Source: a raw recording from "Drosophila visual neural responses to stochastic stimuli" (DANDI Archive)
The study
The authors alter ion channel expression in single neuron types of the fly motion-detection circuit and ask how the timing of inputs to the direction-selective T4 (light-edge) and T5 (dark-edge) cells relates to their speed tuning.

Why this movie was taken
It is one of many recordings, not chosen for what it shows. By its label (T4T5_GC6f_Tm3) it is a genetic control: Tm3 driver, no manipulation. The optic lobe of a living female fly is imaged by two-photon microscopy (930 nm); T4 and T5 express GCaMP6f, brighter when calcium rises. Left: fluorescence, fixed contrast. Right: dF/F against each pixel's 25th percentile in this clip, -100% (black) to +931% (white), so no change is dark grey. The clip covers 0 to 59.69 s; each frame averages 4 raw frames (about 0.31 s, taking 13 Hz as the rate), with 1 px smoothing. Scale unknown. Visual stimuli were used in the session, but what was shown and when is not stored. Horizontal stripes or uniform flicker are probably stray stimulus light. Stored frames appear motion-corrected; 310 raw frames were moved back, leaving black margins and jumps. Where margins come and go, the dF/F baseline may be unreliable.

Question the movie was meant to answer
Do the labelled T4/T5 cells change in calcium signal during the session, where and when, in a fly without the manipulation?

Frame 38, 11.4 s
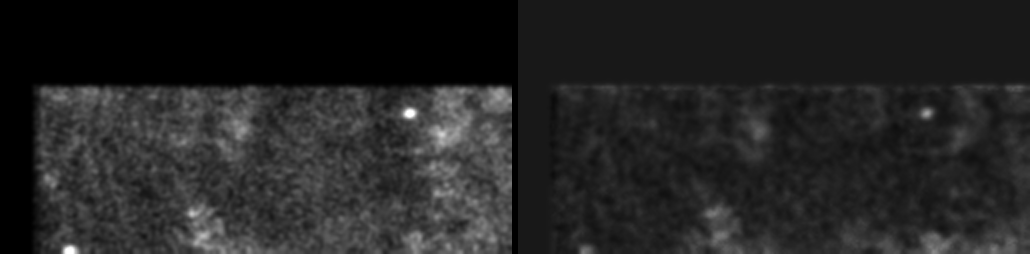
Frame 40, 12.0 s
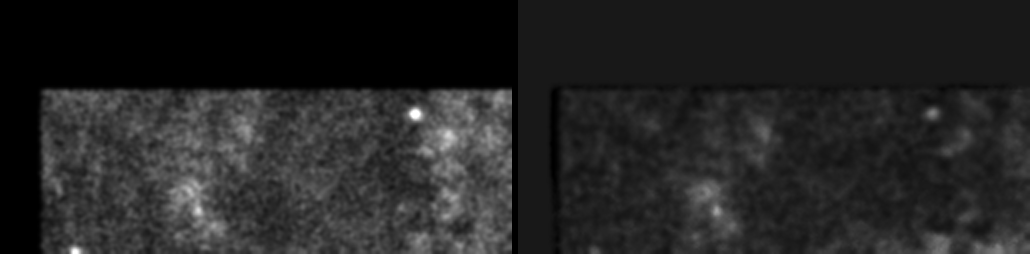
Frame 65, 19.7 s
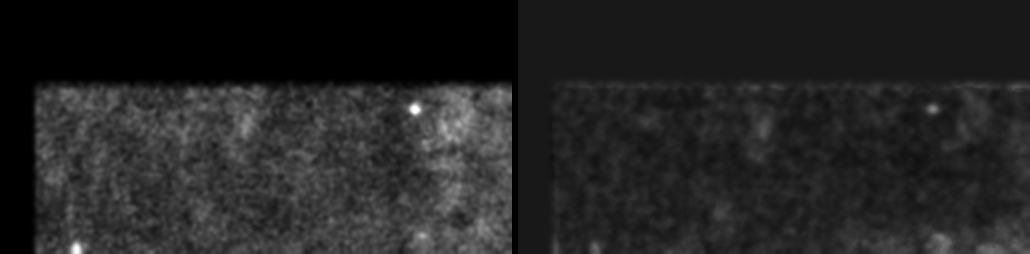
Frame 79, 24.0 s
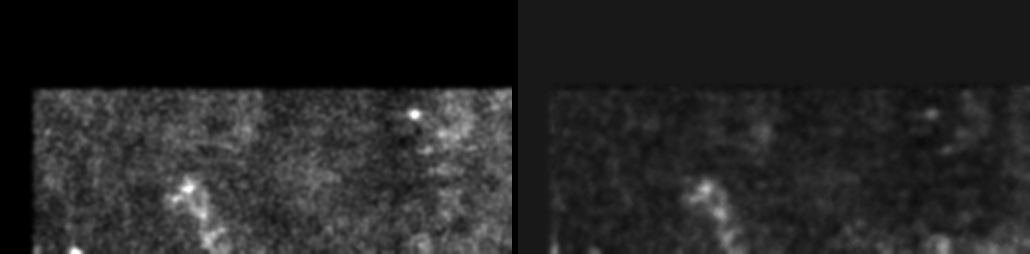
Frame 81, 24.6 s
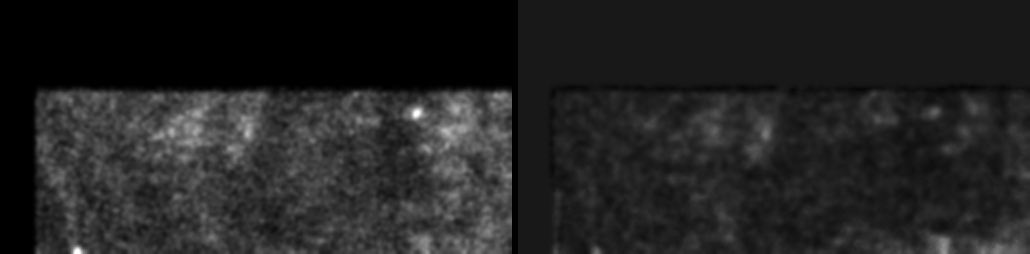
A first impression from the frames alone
Opposite sweeps recruit two adjacent strips, each strongly for one direction only. Seen: activity at 11.4-12.9, 23.7-24.9 and from 59.1 s runs through the neighbouring strip toward the patch end, and the patch rises little or had not yet been reached. At 33.2-35.7 and 45.5-46.8 s the patch itself lights very strongly, activity runs the other way, and the neighbouring strip is weak. Known: lobula plate layers separate T4/T5 axons by preferred direction. Inference: the strips are two layers with opposite preferred directions. This gives a within-fly readout of direction selectivity from stored data that contain no stimulus record.

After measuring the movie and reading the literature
Two neighbouring strips answer opposite motion directions
In a fly's motion-detecting brain region, two side-by-side strips of nerve endings light up strongly for opposite sweeps of activity, a pattern seen clearly in 3 of 6 flies and best explained by the long-known layering of these cells by preferred direction.

The main limits come first. The stimulus record and a layer marker are missing, so the cause and layer identity cannot be tested here, and the source paper could not be opened. The strip pattern is clear in 3 of 6 flies, not all.

T4 and T5 cells report the direction of moving edges, and their axons end in lobula plate layers sorted by preferred direction. The first reader saw two adjacent strips, each strong for one of two opposite sweeps, and read them as two layers.

After alignment to the bright spot, strip A rises 1.68 and 0.46 in events 1 and 2, against 0.37 and 0.16 in strip B; in events 3 and 4 B rises 1.23 and 1.18, against 0.55 and 0.20 in A. All five events sweep in the expected order. Pixels chosen on events 1 and 3 predict all three other events beyond quiet windows in 4 of 6 flies, one of three in 15982692, and none in 15983330.

The image jumps at 30.5 s, and the upper strips' directions are confounded with it in this fly. Quiet-time maps of the strips before and after correlate 0.965, against 0.99 for split halves, so a large plane change is unlikely though a small one is possible. Lower A responds on both sides of the jump, and two Tm3 controls without such jumps show the same strips with the same opposite sweeps.

Selectivity is partial. A's weak peak in event 3 is a separate hump, later than B's, which argues against lateral blur and against the sweep missing A's visual field. Lower B does not separate directions, and the strips converge deep in the frame.

Activity timing is shared across the six flies (mean correlation 0.51, shifted maximum 0.25), so a common stimulus programme is the natural reading. Averaging four frames coarsens timing and clipping lowers peaks, but neither would produce opposite orders in two strips.

The best explanation is two adjacent lobula plate layers with opposite preferred directions, about 0.9. The nearest paper opened, PMC8769539, reports T4/T5 terminals imaged with GCaMP6f and moving edges, with adjacent layers of opposite tuning; PMC5047565 shows direction-specific sublayers. Nothing biological is left as new. The clip is a useful internal check that these recordings carry direction-selective signals.

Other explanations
(1) Focus change at 30.5 s. For: in this fly the upper strips' directions are confounded with the jump, and 0.965 is slightly below the 0.99 split-half value, so a small shift is possible. Against: both strips are visible before and after, lower A responds at 11.7 and 59.7 s, and the pattern occurs in two Tm3 flies with no such jumps. About 0.03.
(2) Retinotopy: each stimulus reaches only one strip's visual field. For: stimulus unknown. Against: in event 3 A has its own weak peak (0.49 at x~210, a trough of 0.35 at x~230, then B 2.26 at x~260), about 0.3-0.7 s after B, so the sweep passes A too. About 0.04.
(3) Strips separate light from dark edges. Against: sweep order reverses with strip; T4 and T5 share layers (established knowledge). About 0.02.
(4) Spontaneous activity or movement. Against: shared timing across six flies. Under 0.01.
Lateral blur from B does not easily explain A's weak peak in event 3, because that peak is separate and later; out-of-plane light is not excluded. In event 1 the weak B signal forms only a small bump (0.38 at x~270), so blur is not excluded there.

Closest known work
Nearest, opened by passages: PMC8769539. Same: two-photon GCaMP6f in T4/T5 axon terminals, moving ON/OFF edges, layer A front-to-back and B back-to-front on average, C upward and D downward. Differs: known stimuli, many planes, finer subtypes.
PMC5047565 (opened by passages). Same: T4/T5 terminals activated in direction-specific sublayers of the lobula plate. Differs: GCaMP5, gratings, diagonal motion.
PMC13211874 (opened by passages). Same: T4/T5 terminals sorted by layer A-D with a direction-selectivity index. Differs: C2/C3 silencing.
PMC5582866 (abstract only): four subtypes, four cardinal directions.
Left as new: no biology.

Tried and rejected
Plane change at 30.5 s: not supported. Duplicate frames: none, minimum frame difference 6.6 grey levels. Region-wide flicker: control and left-background regions drift slowly by 10-20%, with no events over 5 MAD.
Measurements against a general claim: map correlations did not group by direction in 15983330, and in 15982536 events 1 and 3 correlate +0.33; in 15982692 events 1-2 correlate 0.03 and 2-4 -0.03; in 15982261 events 1-5 0.13 and 2-5 -0.22. Some flies have extra activity outside the five windows, for example 15982692 at 6.5-7.7 s and 15982261 at 9.8 s. Event 4 is absent or tiny in 15982692, 15982289 and 15982261. Row-wise strip separation was too noisy in curved strips and was not used.
Processing: averaging four frames (0.31 s) coarsens sweep timing, re-registration by spot and black margins can create edge artefacts, and contrast clips peaks. None would make two strips prefer opposite orders in flies without jumps. dF/F was not used. The 60 s excerpt limits repeats to two or three per direction, the last cut off.

